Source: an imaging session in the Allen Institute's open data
# When the mouse stops braking for new pictures, its own eyes supply the changes

This was meant to be a passive hour. A mouse trained to report changes of picture watched its task replayed with the water spout withdrawn. For about ten minutes it appeared to play anyway: it ran fast, held its eyes almost still and often braked hard when the picture changed. Then the braking lost its link to the screen, and the eyes began to jump from side to side.

Deep excitatory neurons in its primary visual cortex registered both phases. Their responses to changes were nearly twice as large while the mouse was still braking. Afterwards, an unchanged picture seen just after an eye movement recruited at least as many cells as a new picture did. In the last forty minutes the picture changed 239 times and the eyes jumped 574 times. The animal shifted its own view more than twice as often as the screen gave it a different one.

## The circuit and the experiment

Primary visual cortex holds a map of the retina. Each excitatory neuron responds to particular patterns in a small part of the visual field, while inhibitory cells and inputs related to movement and arousal adjust how strongly it responds. The 189 cells studied here lay 375 µm deep, in a patch about 0.4 mm across. That is probably upper layer 5, an output layer of the cortex, or its border with layer 4.

The mouse was a four-month-old male, head-fixed on a running disc. Its excitatory neurons carried the slow calcium indicator GCaMP6s and were imaged 31 times a second. One of eight natural pictures flashed for a quarter of a second, followed by half a second of grey, and repeated for typically nine seconds before another took over. There were 360 changes and 200 omitted flashes. Five minutes of grey came before and after, and ten showings of a short film ended the session. The pictures were not those used in training, but the mouse had seen them in five earlier sessions, including one passive replay. Times below count from the first picture.

Two signals matter. A transient is a clear, abrupt rise of calcium in a cell body, probably a burst of spikes; a cell counts as activated by a flash if it has one within about half a second. The neuropil is the mesh of dendrites and axons between the cell bodies, and its fluorescence pools many neurons. All measurements come from this one session, and other work is named where it is used.

## The mouse brakes at changes for ten minutes

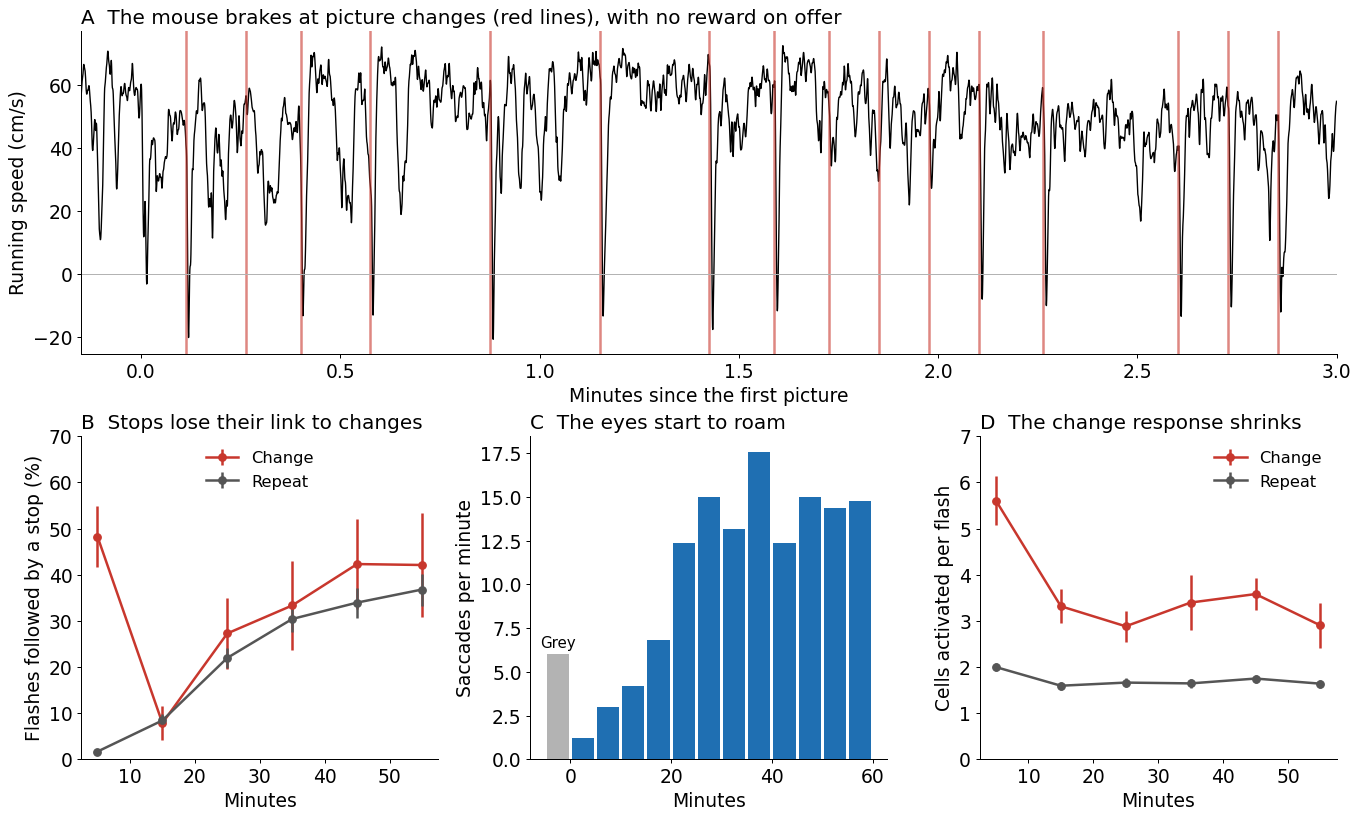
In the first ten minutes the mouse ran at about 48 cm/s. Of 58 changes that arrived while it was running, 28 were followed by a stop, meaning a fall to under a quarter of its previous speed. Only 10 of 507 repeated flashes were. Braking began within about 0.2 seconds of the new picture and was close to all or none: all 28 stops drove the disc briefly backwards.

Over the next ten minutes this link vanished. Stops followed 8% of changes and 9% of repeats. Later the mouse ran in short bouts and stopped often, but about equally after either kind of flash.

The eyes changed too. The mouse made six saccades, or rapid eye jumps, per minute during the opening grey screen. It made only eight in the whole first nine minutes of pictures, although its gaze drifted slowly. Saccades returned in the tenth minute and reached 14 per minute after minute 20. Even during fast running the rate rose about sixfold. The animal was not falling asleep, since it kept running and its pupil was about 5% wider late than early.

Mice performing this task for water slow down after a change (Garrett and colleagues, 2020). The early stops are therefore probably the learned response, which may have faded because no water came. Startle is an alternative that cannot be excluded without seeing the tongue.

## Responses are largest in the first ten minutes

A change activated 5.6 cells on average in the first ten minutes and 3.2 after minute 20. The neuropil's response fell in step, from a brightening of 6.9% to 3.8%.

Slower running does not explain this. With the mouse running and its eyes steady, the count still fell from 5.6 to 2.9 for changes, and from 1.9 to 1.3 for repeats. Nor does the jolt of braking. The neuropil response was already about 60% larger early in the session between 90 and 190 milliseconds after the change, when the mouse had barely begun to slow. Resting fluorescence faded by about a fifth, but the closing film drove more activity than the pictures had, so the cells remained responsive and visible.

Engagement may have raised the gain of the circuit, through feedback from other cortical areas or through neuromodulators. Early changes followed by a stop activated 6.9 cells, against 4.4 for those without one, although that difference was borderline once the identity of the picture was allowed for. Plain habituation is an equally good candidate. The neuropil response was already falling while the braking continued, from 9.5% in the first two minutes to 6.5% in the next eight. The film also lost its effect quickly, evoking 2.8 transients per cell per minute on its first showing and 1.0 on its second, though the rate had climbed back to about 2 by the tenth. The neural decline and the loss of braking overlap in time, but neither is shown to cause the other.

## Repetition weakens a sparse code without erasing it

The picture code was sparse. Of the 189 cells, 144 preferred some pictures over others, yet the median selective cell gave a clear transient on only 2 to 3% of flashes of its favourite. The most dependable reached about 40%. Together, and counting weaker signals too, the cells identified the picture on 75% of single flashes, where guessing gives 12.5%. They managed 84% on changes, where no lingering glow from the same picture could help.

The neuropil began to brighten within 100 milliseconds of a change and reached half its peak at 140. Across the hour it rose 4.4% for a change and 1.5% for a repeat, and the whole decline was complete by the second flash. Each rise rides on the fading glow of the last, however, and when a flash was omitted the neuropil dimmed by 1.8%. Measured against that fall, a repeat evoked about half as much as a change. Such adaptation is standard in this task and has been modelled as the temporary weakening of recently used synapses (Hu and colleagues, 2021).

The cell bodies adapted too, with 3.6 activated by a change and 1.7 by a repeat. But a cell still glowing from the last flash shows a fresh rise less clearly. Allowing for that slow decay, their summed response was roughly 20 to 45% smaller for a repeat, depending partly on how each cell's light is separated from the neuropil's. Selective cells responded only about a fifth less to late repeats of their favourite picture than to its first flash, and many did not decline at all.

The picture remained identifiable through the repeats, about as well from the spatial pattern of neuropil activity as from the cell bodies. One guess is that weakly selective activity adapts most, leaving the best-matched neurons to go on reporting the picture.

Omitted flashes produced no population alarm. On average fewer than one cell became active in the empty slot, and just four cells had reliably more transients there than during a flash.

## A saccade makes an old picture new

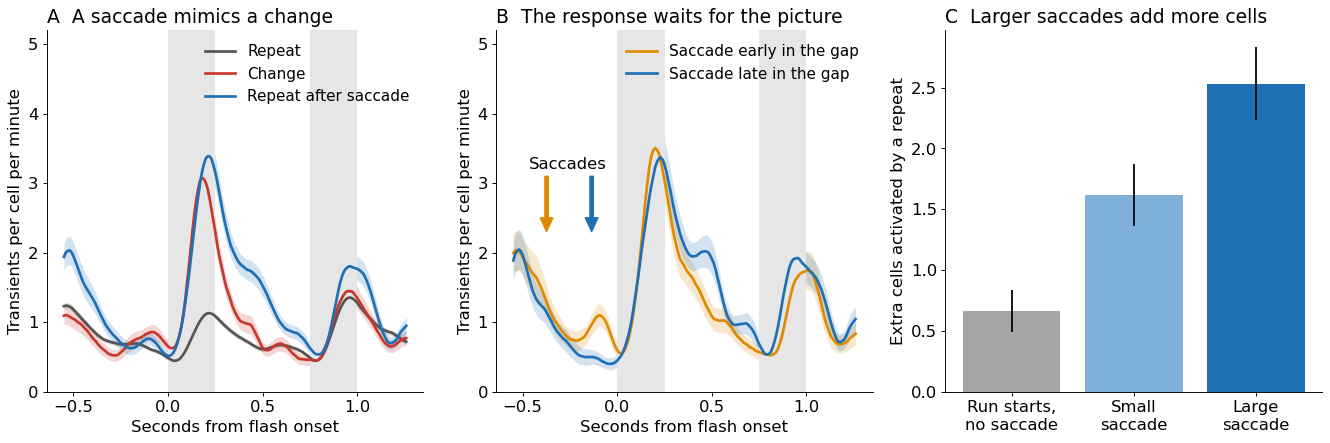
The mouse made 836 measurable saccades, nearly horizontal and typically about 7% of the width of the eye, which is on the order of ten degrees. Some fell in the grey gap between two flashes of the same picture. These form a natural experiment: the screen repeats itself, no picture sweeps across the retina, but the next flash lands in a new place. In the figure, grey bands mark the flashes and errors are standard errors.

After minute 10, a repeat seen with steady eyes activated 1.2 cells, and a real change activated 2.8. A repeat following a saccade activated 3.5, averaged over more than 200 occasions. The neuropil responded alike to the real change and the self-made one, at 4.0% and 4.1%, against about 1% for an ordinary repeat. By the following flash most of the excess had gone.

The extra activity waited for the picture. When the eyes moved about 0.37 seconds before the flash, activity peaked 0.20 seconds after its onset. When they moved 0.14 seconds before, it peaked at 0.23 seconds. A burst driven directly by the movement would have shifted with it.

Saccades often accompanied the start or end of a run. Starting to run without a saccade had an effect of its own, adding about 0.7 cells to a repeat and brightening the neuropil by 2.7%. But with running, pupil, brain motion, picture and time accounted for, a saccade still added 2.0 cells (95% interval 1.6 to 2.3).

The probable mechanism is that adaptation belongs to a place on the retina. A shifted picture reaches fresh synapses and suits different cells, much as a new picture would. In keeping with this, the larger half of the saccades added 2.5 cells and the smaller half 1.6. The amount of activity in this patch is then an ambiguous sign that the world has changed, and the steady gaze of the first minutes would have spared the mouse that ambiguity.

Some results suggest an additional signal. Saccades more than doubled the summed response of the cell bodies to the next flash, which real changes did not. Even on the grey screen they raised transients by about 40%, though this was clear only in the opening period and the screen's edges were still visible. Other work shows that the pulvinar, a thalamic nucleus, sends mouse visual cortex a non-visual saccade signal (Miura and Scanziani, 2022), and that saccade responses are commoner in deep excitatory cells than in superficial ones (King and colleagues, 2023). Such an input could be amplifying the next flash, as could unmeasured face movements or attempted head turns that accompany saccades.

## A cell's favourite picture depends on gaze

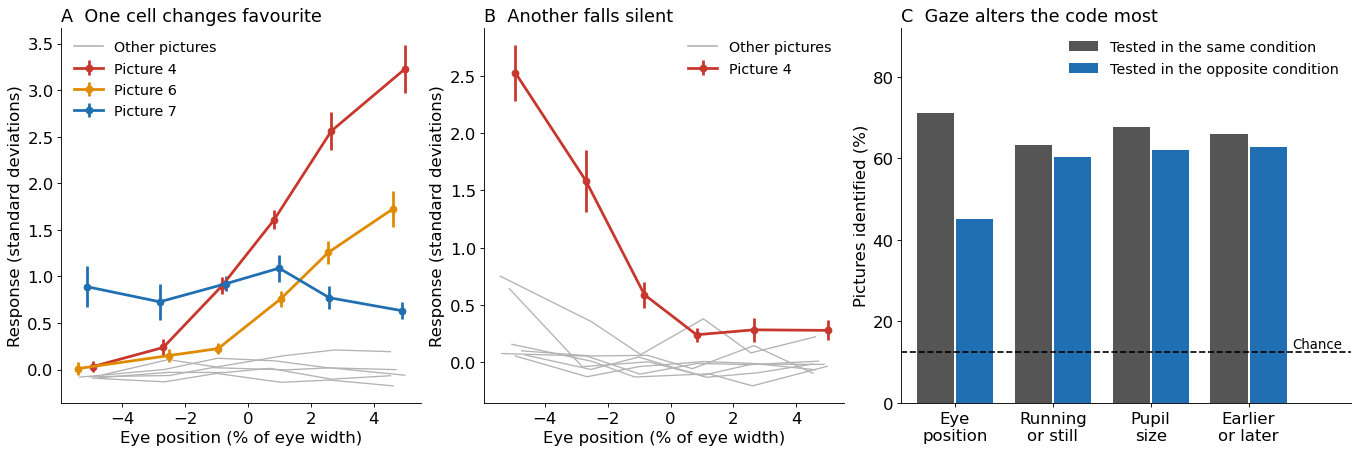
The eye's position mattered as well as its movement. In 75 cells, or about 40%, the response to particular pictures depended on where the eye was pointing, beyond any effect of running, pupil or time. The figure shows two strong examples. One cell ignored a picture at one end of the eye's range and preferred it to all others at the opposite end. Another cell answered the same picture with the reverse dependence.

The two outer thirds of the eye's range lay about one typical saccade apart. The picture preferences of selective cells, measured on separate trials, correlated at 0.75 within one gaze direction and at only 0.35 between the two. A readout of picture identity learned at one gaze was right on 71% of new flashes at that gaze and 45% at the other. The loss was just as large when the mouse was running in both cases. By comparison, switching between running and stillness, between small and large pupil, or between earlier and later trials each cost less than 10 percentage points.

The switch was immediate. On the first flash after a saccade, the population already resembled the pattern typical of the new gaze more than that of the old, with correlations of 0.20 and 0.11.

This is what receptive fields fixed to the retina should do as different parts of a scene slide into them. Receptive fields were not mapped, so that explanation is an inference. Part of the code did survive the shift, since 45% is well above chance, and most flash-to-flash variation in single cells remained unexplained. Still, gaze rearranged the picture code more than any other state measured.

## Running lowers background activity and raises visual activity

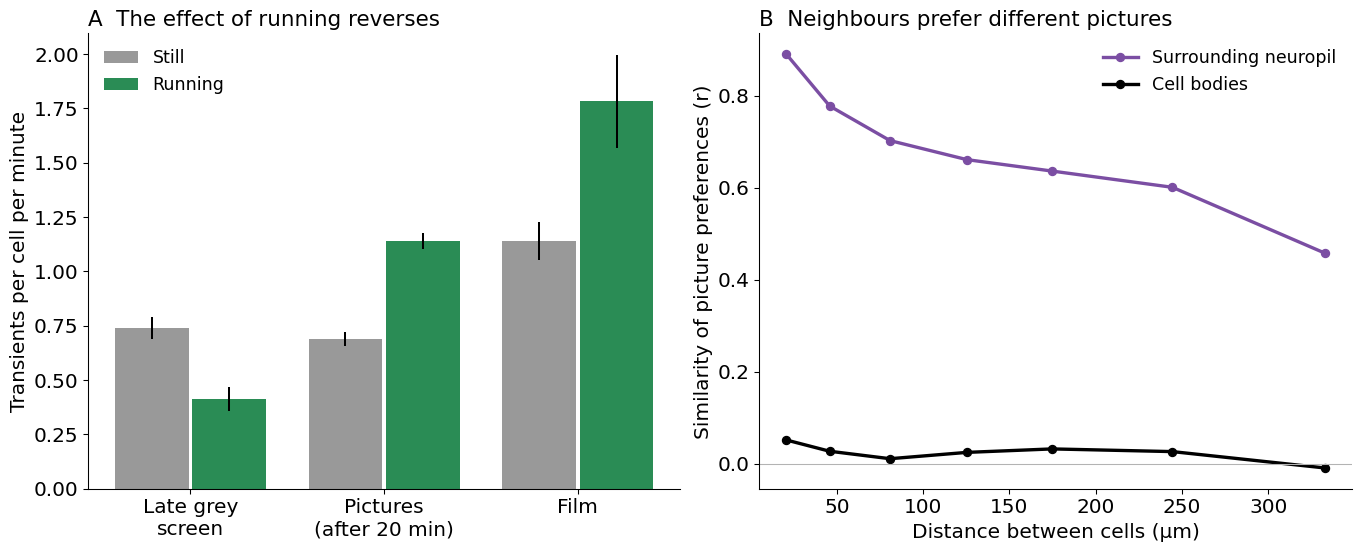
With pictures on the screen after minute 20, running raised the rate of transients from 0.69 to 1.14 per cell per minute, and 148 of the 189 cells shifted in that direction. During the film it raised the rate from 1.14 to 1.78. On the late grey screen it did the opposite, lowering the rate from 0.74 to 0.41. Stillness here mostly means pauses of two or three seconds between runs, not prolonged rest. The quietest stretch of the session was the opening grey screen, when the mouse ran at 45 cm/s. The rate then was 0.21, and only 31% of cells had any transient in four and a half minutes.

In a pausing mouse, then, flashing pictures produced about as many transients overall as a blank screen, although they shaped which cells fired. In a running mouse they produced nearly three times as many. The reversal held when the moments after saccades were left out and when eye position was matched. The pupil widened with running, but a wider pupil within running periods brought no further activity.

The suppression on grey was uneven. Ten cells supplied about half of it or more, and it rests on only five minutes of recording. Other work finds that running increases visual responses on average while having mixed effects on the baseline activity of excitatory cells, and that on a grey screen it excites most somatostatin and VIP interneurons, two inhibitory classes (Dipoppa and colleagues, 2018). Added inhibition could hold down spontaneous bursts while strengthened visual input breaks through. No inhibitory cells were recorded here to test that.

## Neighbouring cells share little, with or without a stimulus

Nearby patches of neuropil preferred the same pictures. Their preferences correlated at 0.89 within 30 µm, where the patches partly overlap, and at 0.46 beyond 300 µm. The cell bodies embedded in them showed almost no such order, with correlations of 0.05 within 30 µm and 0.02 farther apart. The neuropil probably reflects the smooth map of the retina, blurred further by the optics, while each neuron selects its own features from the local part of the scene.

On the late grey screen, cells more than 30 µm apart were almost independent, with mean correlations of about 0.002 to 0.02, depending on how much neuropil light is removed. Closer pairs reached 0.03 to 0.05, which shared light could explain. These values leave out fluctuations common to the whole neuropil, and so understate global coordination.

Spontaneous activity bore only a faint resemblance to evoked activity. Cells that were busy on grey tended to be busy during pictures, with a rank correlation of 0.38. But how much a pair fired together on grey was barely related to whether it liked the same pictures, at a correlation of 0.02. Five minutes of sparse activity could hide weak assemblies, but there was little sign that groups of similarly tuned cells were reactivating together.

## What this session adds

These deep neurons formed a sparse, locally mixed code for pictures that was tied closely to the eye's position. That code stood further above background activity during running, and the average saccade refreshed it at least as strongly as a new picture. The label "passive" covered two quite different conditions: about ten minutes of steady gaze, braking and large responses, then a long stretch in which the eyes shifted the picture more often than the screen replaced it. Whether mice hold their eyes still in order to detect changes is a guess that one animal cannot settle. It predicts that, in the rewarded task, a saccade just before a repeated picture will sometimes provoke a false report.

